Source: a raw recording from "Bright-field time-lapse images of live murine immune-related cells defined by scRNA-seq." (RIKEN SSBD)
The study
The depositors filmed single live mouse cells, isolated each with an automated cell picker and assigned its type by single-cell RNA sequencing. One set covers three cell lines (T cell, leukemia, hematopoietic progenitor), the other primary blood CD4+ T, CD8+ T and B cells.

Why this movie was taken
It is one of many recordings pairing a cell's bright-field appearance over time with its sequencing-defined type. This cell was typed as the hematopoietic progenitor line; the three lines were apparently imaged as a mixture (inferred from the file name). Greyscale transmitted light, one focal plane, Nikon Ti2-E, 20x objective. There is no fluorescent marker; brightness is optical contrast and depends on focus. 30 frames, 1 min apart, 0 to 29 min. The field is a 32 x 32 µm crop, enlarged 4x by bicubic interpolation to 0.08 µm per pixel (originally 0.32), so fine detail is limited. Contrast is fixed; no frames were dropped or averaged. The crop appears to be re-centred on the cell in each frame, so travel across the dish cannot be read. No treatment or stimulus is recorded; medium, temperature and substrate are unknown. Any other cell in view is of unknown type.

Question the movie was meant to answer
What do the outline, size and internal texture of this cell look like over 29 min, and do they change or stay the same?

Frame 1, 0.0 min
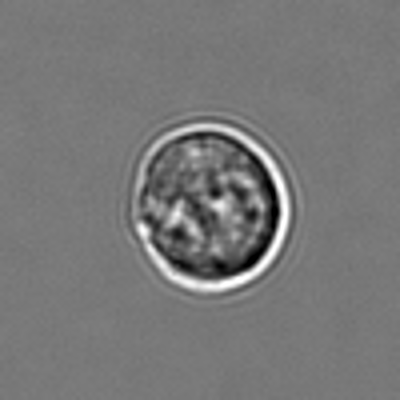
This cell is a mouse hematopoietic progenitor, a line type that normally grows suspended in medium and divides without settling into one blood lineage. In related lines, a large nucleus fills most of the cell, surrounded by a thin layer of cytoplasm holding mitochondria, vesicles and ribosomes. Beneath the membrane, an actin-myosin cortex pulls inward against internal pressure; an unattached cell therefore rounds up, and local changes in cortical tension or membrane anchoring can produce blebs, ruffles or a polarised shape. The recording asks how much of this activity shows over 29 min without a recorded stimulus.

At the start the progenitor is rounded and apparently intact, about 11-12 µm across, with a continuous, sharply refracting edge and no extended protrusion, as expected if cortical tension dominates and adhesion is weak. One small spot on its flank interrupts the smooth contour beside a slight notch; it could be a small bleb, a membrane fold or attached material, and later frames may decide. The interior is coarsely mottled, probably from organelles and nuclear structure overlapping in projection, but no nuclear boundary can be identified. The cell has no cleavage furrow, so it is not in cytokinesis; its earlier cell-cycle stage cannot be read.

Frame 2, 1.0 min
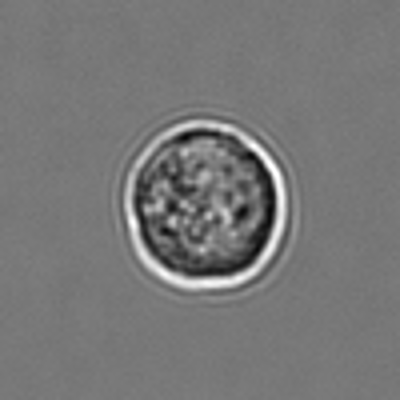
The progenitor's cortex is remodelling locally within a minute while the cell stays round. The flank that was flattened and notched has filled out, and its bright spot has faded into a nearly continuous edge. A transient membrane fold or a small bleb being drawn back by actin-myosin would fit; in other cells blebs typically retract in about a minute. Attached material is now less likely, though the cell could have rolled and carried the spot out of view. The opposite upper shoulder has become slightly angular, perhaps from uneven cortical tension, but no protrusion or lasting front-rear polarity has formed.

The cell is slightly broader across the filled-out flank with almost unchanged height, which suggests a shape change or rotation rather than measurable swelling. Its interior now looks finer and more granular, and few spots can be matched. Organelles probably moved, but rolling or a small focus shift could produce the same rearrangement.

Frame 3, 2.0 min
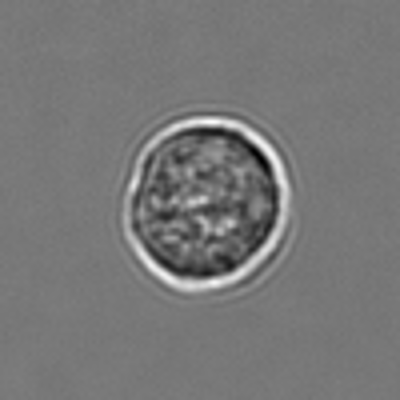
The progenitor keeps reshaping its cortex at low amplitude, rounded overall but never quite settled into a sphere. The flank that had filled out now bends inward along its upper part and bulges gently below, while the diagonally opposite lower side has flattened and the angular shoulder has smoothed. Such shallow bends come and go within a minute, which fits small, shifting imbalances in actin-myosin tension or membrane-cortex attachment better than a committed protrusion, although a slightly irregular cell rolling could look the same. A faint line just inside the bulging flank may be a membrane fold or the cortex beneath a shallow bleb, but an optical fringe is equally possible.

The cell's profile is about 0.4 µm larger in both width and height than a minute earlier. Its internal contrast falls at the same time, so slight flattening or defocus explains this as well as swelling would. The sharp dark spots inside have given way to softer, streakier mottling, and few can be followed; organelle movement, rotation and a focus shift remain inseparable.

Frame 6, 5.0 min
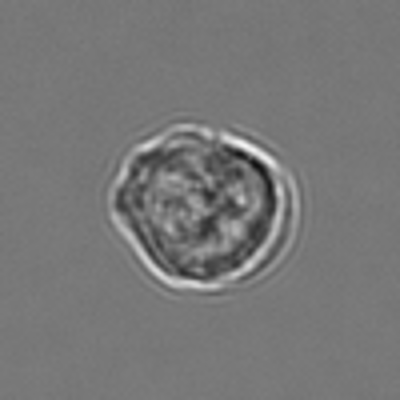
The progenitor has moved from faint cortical ripples to blebbing-like remodelling of its whole outline. It was nearly smooth and round at 3 min, and by 4 min a cap of edge had lifted above a sharp notch at one upper shoulder. Most of the change came in the last minute: the cell broadened by about 2 µm, shortened by about 1 µm, and drew one side into a blunt corner.

A smooth, organelle-poor crescent about 1 µm deep now lies outside the inner edge of the opposite side, and a small bulge with an inner arc sits on top. Both fit membrane pushed off the cortex by internal pressure, with the inner line marking the old cortex; a thin ruffle or a tilted, partly defocused edge could look similar. The recurring inner lines make the optical-fringe reading at 2 min less likely.

With bulges on several sides, no single front is established. A bright, vesicle-like spot seen at 4 min can no longer be identified, through movement or focus.

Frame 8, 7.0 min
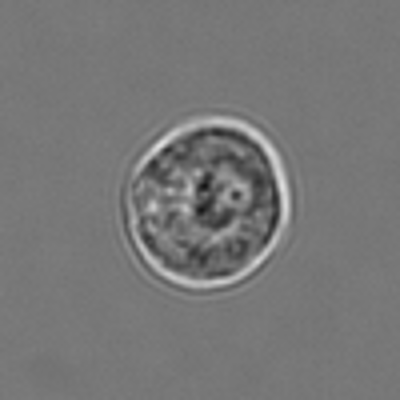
The progenitor is pulling back from its blebbing-like episode and takes about two minutes to become round again. Most of the narrowing came in the first minute: by 6 min the organelle-poor crescent, the small bulge with its inner arc and the pointed corner were gone. The cell was still uneven, however, oval at about 14.5 by 13 µm, with a blunt shoulder above the former corner, a kink at the top and pale, smooth bands thickening the lower flanks. Those bands could be shallow membrane bulges not yet drawn in, or membrane sloping out of focus. By 7 min the bands have gone and the edge is nearly smooth, with one flattened upper side. The cell is about 2 µm narrower than at 5 min and slightly taller, so the earlier broadening was a reversible shape change rather than growth.

In other cells, actin reassembles beneath a bleb membrane and myosin draws it inward over 1-2 min [PMC4632591], which would suit this recovery. A collapsing ruffle or a roll of the cell remains possible. No protrusion persisted to set a front.

Dark spots now sit centrally beside a pale, round patch with a dark centre. This could be a vesicle, a granule with diffraction rings or part of the nucleus with a nucleolus; the broader edge hints at a focus shift.

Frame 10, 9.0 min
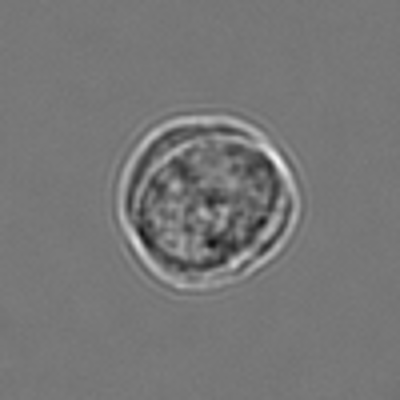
The progenitor has entered a second, more extensive blebbing-like episode. It stayed nearly round through 8 min, with only a thickened lower edge hinting at change. Within the next minute, broad crescents appeared on opposite flanks: one about 2 µm deep around the upper shoulder, the other just over 1 µm deep and lower. Each lies outside a sharp inner line and is smoother than the granular cell body, as expected if pressure lifts membrane off the cortex, fluid fills the gap and organelles stay behind the old cortex. The larger inner line meets the outer edge at both ends, which fits membrane still anchored at the margins of a bleb, though a thin ruffle folded over the cell could look similar.

The cell is over 1 µm broader with similar height, but one focal plane cannot show whether its volume rose. Recurrence about four minutes after the first episode suggests repeated cortical instability, still without a single front. The pale patch with its dark centre was already unidentifiable at 8 min, so its nature stays open.

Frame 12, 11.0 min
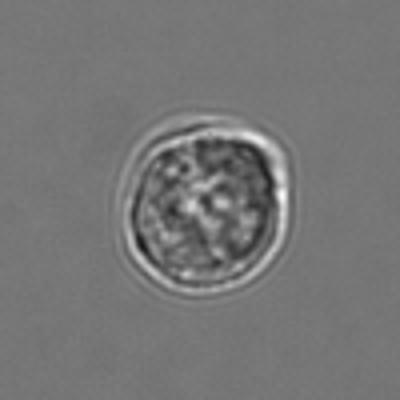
The progenitor is winding down its second blebbing-like episode, and its two flanks recover differently. By 10 min the broad upper crescent has thinned to a more even band about 1.5 µm deep, reaching farther down the flank, while the lower crescent has collapsed into a puckered notch with a broken outer edge. Bleb membrane pulled in by actin-myosin often wrinkles in other cells [PMC4632591], which would explain this pucker; a folding ruffle is also possible. The edge there is smooth again at 11 min and nothing has spilled out, so rupture is unlikely.

Most of the narrowing, about 1.5 µm, comes in the last minute. A faint cap remains outside the upper cortex, either residual bleb membrane or an edge out of focus. The cell has not yet evened out, because the neighbouring upper shoulder now juts out as a blunt corner with a thick, pale rim, making the cell about 14.5 µm long on that axis against 13 µm across. Pressure may have moved to that stretch as the crescents were drawn in, though a roll could also bring a corner into profile. No front has lasted through the cycle. The interior looks coarser, with bright and dark patches near the centre, but organelle movement cannot be separated from rotation or refocusing.

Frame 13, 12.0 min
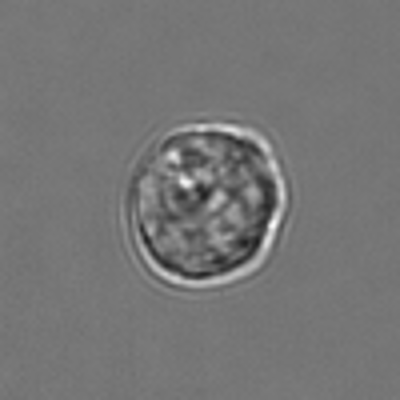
The progenitor has finished recovering from its second blebbing-like episode: the faint cap above the upper cortex is gone and a single sharp edge closes the top. The cell is about 1 µm shorter with nearly unchanged width, most of which the lost cap accounts for, so this is no evidence of volume loss. The cap's disappearance within a minute fits residual bleb membrane drawn back onto the cortex by actin-myosin, although a tilted edge returning to focus would look similar.

Tension has not become even around the cell. One flank comes to a blunt corner above a flattened stretch, while on the opposite upper flank the edge has dimmed beside a pale, smoother strip. That strip could be a shallow new bulge or simply membrane sloping out of focus. Two bright, compact spots now lie near this flank, possibly refractile vesicles or granules, but they cannot be matched confidently to the earlier central patches. No lasting front has formed.

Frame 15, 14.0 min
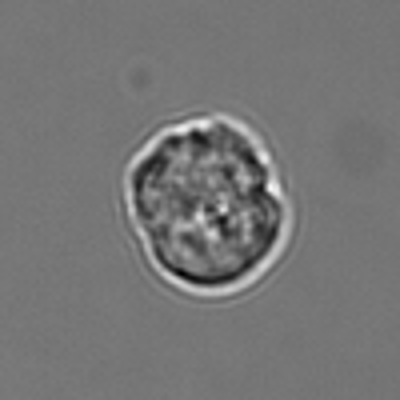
The progenitor has entered a third bout of cortical deformation, now creasing and elongating rather than lifting broad crescents. At 13 min it was still compact, with one shallow dent in the upper flank where the pale strip had been. The edge there was sharp again, so any bulge had been small and short-lived, or the strip was only a focus effect. Most of the change came in the next minute, when the cell lengthened by about 1 µm, its top became kinked and angular, and a sharp notch cut into one flank.

Below the notch, a small rounded bulge carries faint inner lines. Uneven actin-myosin contraction could pinch the cortex here while pressure pushes out the neighbouring membrane; a folded ruffle also fits. A shallower dent on the opposite flank sits lower, so the two do not form a clear cleavage furrow. Deformation on several sides again argues against a settled front. The bright and dark central spots cannot be traced from 12 min.

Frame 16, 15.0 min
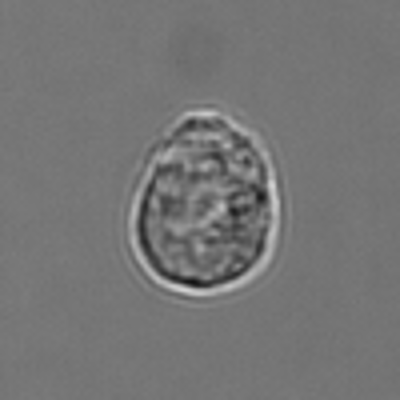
The progenitor has gathered its scattered deformations into one axis, becoming pear-shaped with a single tapered, blunt end and a broad, smooth, rounded opposite end. Within a minute the sharp notch, the small bulge below it and the shallow dent on the other flank all smoothed out; their disappearance further weakens a cleavage-furrow reading. A dark spot beside the former notch may be a remnant fold.

The cell is over 1 µm narrower at nearly the same length, so it tapered by drawing in its flanks rather than by extending. Stronger actin-myosin contraction around one end could do this, though a roll showing a different profile would look similar. A smaller projection is not evidence of volume loss.

Faint bands cross the tapered end, probably membrane folds or an old cortex beneath a bulge. This is the clearest polarity so far, but whether that end is a front, a rear or another transient depends on whether it persists.

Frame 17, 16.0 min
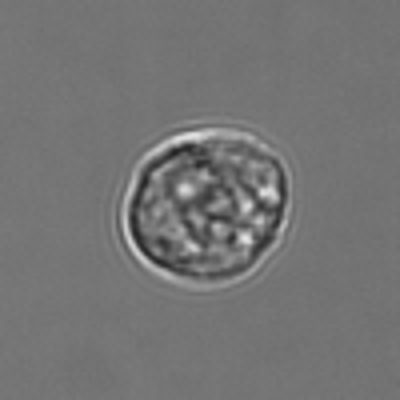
The progenitor has lost its pear shape within a minute, so the tapered end was another transient rather than an established front or rear. The cell shortened by about 2 µm along the former long axis and broadened by nearly as much across it, leaving a slightly oval body. Relaxation of a contracted actin-myosin zone around the tapered end would let internal pressure round the cell again. A pear-shaped cell tipping so that its long axis points partly toward the viewer would look similar. The opposing changes in length and width give no evidence of a volume change.

The cortex is still uneven: one upper flank is flattened, and a shallow dent indents the lower flank diagonally opposite. The faint bands across the former tapered end are gone, as expected if folds opened out or rolled from view. Several bright, compact spots, probably refractile vesicles or granules, now stand out, mostly toward one flank. Their abrupt appearance fits rotation or refocusing better than new formation.

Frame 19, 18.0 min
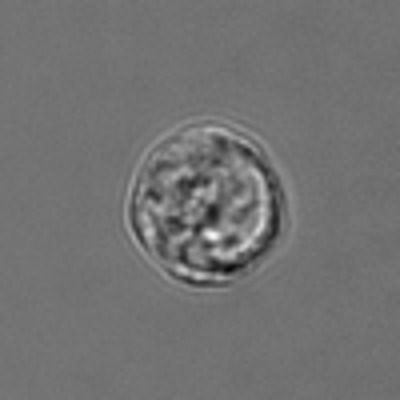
The progenitor has begun a fourth bout of cortical deformation, with the active site shifting around its edge within a minute. At 17 min one upper shoulder bulged beside a slightly sunken top, with a curved inner line beneath it, while the dented lower flank straightened and showed a doubled edge. By 18 min that shoulder had drawn in, and a shallow crescent under 1 µm deep, with its own inner line, lay along the lower edge. Retraction of one bleb while pressure lifts membrane elsewhere would fit, as would a fold carried round by rolling.

A bright arc now runs about 1 µm inside the former bulging side. It could be an old cortex beneath lifted membrane or perhaps the nuclear margin, but the rim's contrast also changed, so a focus fringe is equally possible.

The cell is slightly narrower and taller, giving no evidence of a volume change. Most bright spots of 16 min cannot be matched, and no front has persisted.

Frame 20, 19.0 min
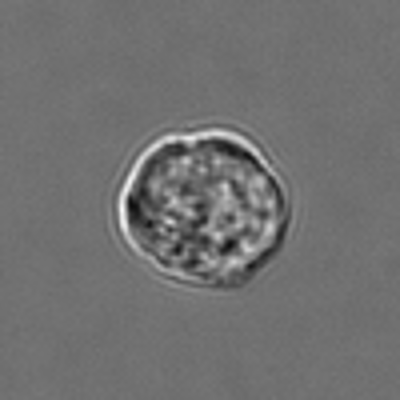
The progenitor is continuing its fourth bout of deformation, again moving the active sites rather than returning to a sphere. Within a minute it broadened by more than 1 µm and shortened by roughly half that, while a shallow dent formed in the top between two low shoulders. Local actin-myosin contraction at the dent, with pressure pushing out the neighbouring cortex, would fit; a roll showing a different profile would look similar.

The lower crescent has largely collapsed onto the body, as a retracting bleb would. A small, smooth blunt corner remains at one end of the lower edge, perhaps residual or newly lifted membrane. The long inner arc has gone and granular texture now reaches closer to that flank, so the arc was probably a transient fold, lifted-membrane boundary or focus effect rather than a stable nuclear margin. The rim's contrast has strengthened on the opposite side, so tilt or refocusing contributes, and the finer interior cannot be read as organelle movement. No front has formed.

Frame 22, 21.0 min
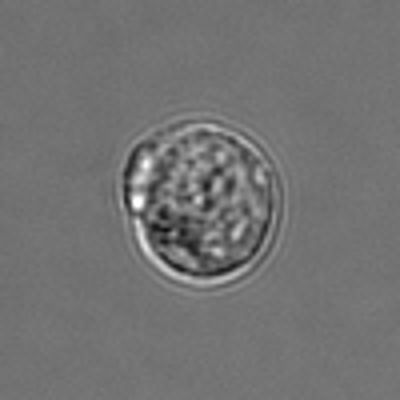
The progenitor has eased its fourth bout of cortical deformation, then raised a new, more localised bulge rather than coming to rest. By 20 min the top dent and lower blunt corner had smoothed away, leaving an oval cell with one narrower upper end and a flattened, slightly indented lower flank. Within the next minute the cell rounded, losing just over 1 µm of width while its height changed little, and a low cap appeared where the narrower end had been. A sharp notch marks the cap's lower limit.

Local membrane detachment, or outward pressure beside a contracted actin-myosin patch, could form this cap. Unlike the earlier smooth crescents, it contains bright, compact spots. They could be refractile vesicles carried into the bulge. However, the cap's edge has turned from bright to dark, so its membrane is probably tilted or at another height, and the spots just inside may be light bent by that edge or a fold. One spot lay near the indented flank at 20 min, but whether it moved into the cap is uncertain. Rolling also remains possible, and no front has persisted.

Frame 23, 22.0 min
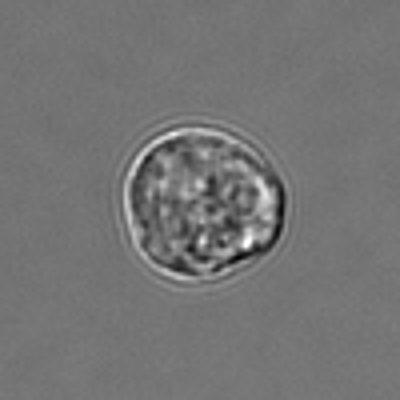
The progenitor has lost its cap on one flank and now bulges on nearly the opposite side, so the unstable part of its outline has jumped across the cell within a minute. The former cap and notch have become a smooth, sharp edge, while the opposite flank swells into a blunt lobe beside a flattened, slightly indented lower flank. Retraction of the first bulge by actin-myosin, with pressure pushing out a weaker cortical patch elsewhere, would fit.

The new lobe also holds bright, compact material, one spot lying near its indentation, so it could be the same cap rolled into another view. A simple turn within the image plane would put the notch at the lobe's other end, so a roll through depth would be needed. A bright arc about 1 µm inside the lobe may be the old cortex or a fold. Like the cap, though, the lobe has a dark edge with bright material just inside, the reverse of most of the rim, so tilted membrane focusing light could produce both the arc and the spots.

The cell is only about 0.5 µm broader and about 0.5 µm shorter, giving no evidence of swelling; the reversal again argues against a stable front.

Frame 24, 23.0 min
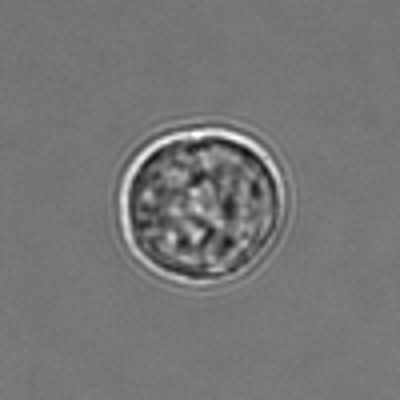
The progenitor has become almost round again within a minute, losing both the blunt lobe and the indentation beside it. The dented lower flank filled outward while the lobe blended into the curve, so tension seems to have evened out: a contracted actin-myosin patch relaxing at the dent would let internal pressure push that stretch out. A roll carrying the lobe out of profile would look similar.

A faint line remains just inside the filled-out flank, close to where the indented edge ran. It could be the old cortex with membrane newly lifted over it, or a flattening fold. If the first, this rounding is partly a shallow bleb and not full rest.

Width and height differ little from 22 min, giving no evidence of swelling, especially as the rim is thicker nearly all round, which suggests refocusing. The lobe's bright spots and inner arc are gone, so neither can be treated as a fixed structure. Again, no front has persisted.

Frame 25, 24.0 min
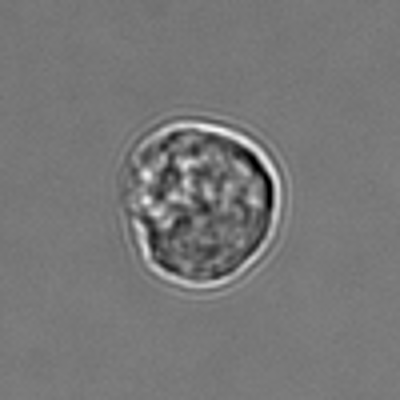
The progenitor's near-round state lasted no more than about a minute before one side deformed again. The side that was smooth and sharply edged now carries a low, granular bulge with a dimmed margin. Below it, a small notch leads into a flattened stretch. Actin-myosin contraction at that stretch, with pressure pushing out weaker cortex beside it, would fit. The thick dark inner rim on the opposite flank suggests that tilt or refocusing also contributes.

Bright, compact spots again crowd the bulge, as in the notched cap at 21 min and the lobe at 22 min. Their return tempers my reading at 23 min: they may belong to a lasting vesicle- or granule-rich region that rolls in and out of view, though folds focusing light could also recur. The faint line inside the flank that had filled out is gone, as expected if a shallow bleb or fold settled.

The cell is slightly narrower and taller, giving no evidence of a volume change. The blurred margin shows no spilled contents, so rupture is unlikely.

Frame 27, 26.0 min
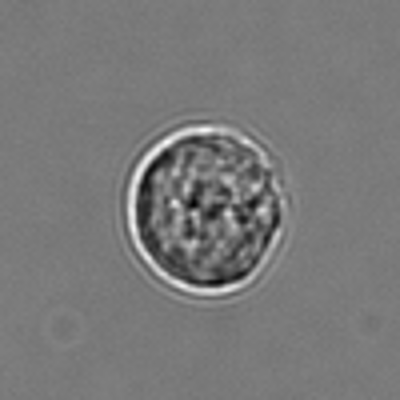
The progenitor retracts its granular bulge, then becomes uneven on nearly the opposite flank, so deformation moves around the cell again without setting a front. By 25 min the bulge has drawn in to a puckered edge and the cell is slightly narrower, as if actin-myosin were gathering loose membrane. A smooth arc inside the lower edge could mark a shallow bleb or fold. By 26 min both are gone, that flank is smooth, and the other carries a dim, broken margin above a flattened stretch.

This near mirror image resembles the switch at 21-22 min. With the thick dark inner rim also changing sides, a roll through depth becomes more plausible, though new cortical contraction remains possible. The bright spots are less crowded, so a lasting granule-rich region is still unproven.

A tiny dark projection beside the puckered edge at 25 min disappears within a minute; it could be a small bleb, shed vesicle or passing particle. The width recovers by 26 min, arguing against lasting shrinkage.

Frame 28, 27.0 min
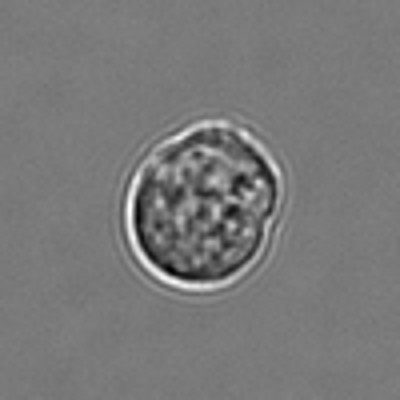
The progenitor has started a fresh blebbing-like bulge at its top while the uneven flank resolves into a bulge above a notch. A low, smoother cap now forms the top, bounded below by a bright arc up to about 2 µm inside the edge, with the adjoining upper flank bent inward. Internal pressure lifting membrane off the cortex would leave such an organelle-poor cap, the arc marking the old cortex; a ruffle folded over the cell could look similar.

On the flank, the dim, broken margin is sharp and continuous again, so rupture there is unlikely. The notch lies near where that margin met the flattened stretch at 26 min, and bright and dark granular material still sits beside it. That continuity favours local actin-myosin contraction over a large roll during this minute, although the spots cannot be matched singly.

Width and height barely change, giving no evidence of swelling. Deformation at two sites still sets no front.

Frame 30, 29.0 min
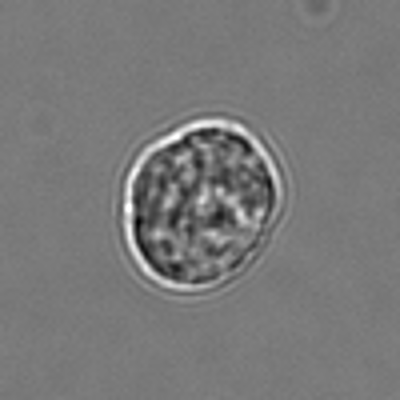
The progenitor ends the recording still adjusting its cortex, but it now holds one uneven shape longer than before. By 28 min the top cap and its inner arc have merged into a smooth curve, as expected if bleb membrane were drawn back, while the neighbouring shoulder swells and the notch below opens into a shallow dent with a dim, doubled margin. By 29 min the shoulder has drawn in, that flank is nearly straight, and the upper side opposite bends gently inward. Even so, the cell stays slightly elongated along much the same axis from 27 to 29 min, about 14 by 12 µm, whereas earlier elongated shapes were lost within a minute or two. Contracted or weakly supported patches on the two flattened flanks could last several minutes, or the cell may simply be rolling less. Three frames are too few to call this polarity, and neither end has extended as a front.

Width and height end nearly as at 27 min. Over 29 min, the outline repeatedly deforms and recovers without a lasting front, division, visible rupture or evident net growth. The interior stays granular, but a ring-like pattern at 28 min is lost by 29 min, so organelle motion remains inseparable from rotation and refocusing. Whether this blebbing-like activity is normal for the line or reflects stress cannot be judged from this cell alone.

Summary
This rounded hematopoietic progenitor repeatedly deforms and recovers, probably as actin-myosin cortical tension works against internal pressure under weak adhesion. It began nearly round at 0 min. Edge ripples gave way to blebbing-like bulging at 4-5 min, which was mostly reversed by 7 min. At 9 min broader, organelle-poor crescents up to about 2 µm deep lay outside sharp inner lines on opposite flanks, as expected if membrane lifts off the cortex; they were gone by 12 min. The cell then creased and elongated at 14 min, became pear-shaped at 15 min and slightly oval at 16 min. From 18 min smaller bulges and dents shifted around the outline: a cap at 21 min, an opposite lobe at 22 min, near-roundness at 23 min and new bulges at 24 and 27 min. From 27 to 29 min it held a slightly elongated, uneven shape. The movie shows no division, visible rupture or lasting front. Cortical forces are inferred, and rolling or folding ruffles could explain some changes.

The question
The movie answers this partly: clearly for outline, reasonably for projected size, poorly for texture. The outline changes throughout and usually keeps little likeness to itself after 1-2 min, yet keeps returning toward round: compare 0 (round), 9 (crescents), 15 (pear), 22 (lobed) and 29 min (one flank flattened, another bent inward). Only the last three frames keep nearly the same uneven shape. Projected width and height each range over about 2.5-3 µm, roughly 11.5 to 15 µm, but the first and last frames have nearly the same area, about 130 µm² to the outer edge of the rim, so no net growth is evident; one focal plane cannot give volume. The interior stays granular throughout, but its pattern one minute later matches little better than a pattern ten minutes away, so organelles cannot be followed, and rotation and refocusing also alter it. No nucleus can be outlined confidently. Three other recordings of this line show outline changes of similar size, while the one leukemia cell compared changes about half as much. This restlessness is therefore not peculiar to this cell, although a stress shared by the recordings cannot be excluded.

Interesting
1. Bouts of deformation recur, clearest at 5, 9-10, 14-15 and 20-22 min. Tension and membrane-cortex attachment might fail and recover in cycles. In other cells a bleb expands in about 10-30 s and retracts over 1-2 min [PMC4632591], so 1 min sampling would miss much of each cycle. I am confident of recurrence, but not of a rhythm. Imaging every few seconds with actin and membrane markers, with and without a myosin inhibitor such as blebbistatin, would test this.

2. The site of deformation usually moves. The lower flank carries a crescent at 9 min, dents at 16 and 22 min and flattening at 29 min, but the opposite upper flank is drawn in almost as often, so there is little sign of one permanently weak patch. The uneven shape held at 27-29 min is the exception and could reflect a longer-lived contracted patch, a local contact or less rolling. Confidence is good for the shifting sites, low for cause. A surface bead with z-stacks would separate cortical change from rolling.

3. Bright compact spots crowd bulges at 21, 22 and 24 min, perhaps vesicles or granules entering them. Confidence is low, because they lie just inside stretches of edge that have turned dim or dark, most clearly at 21 and 22 min, where tilted membrane can focus light. Lysosome, mitochondrial and membrane dyes imaged in three dimensions would decide.

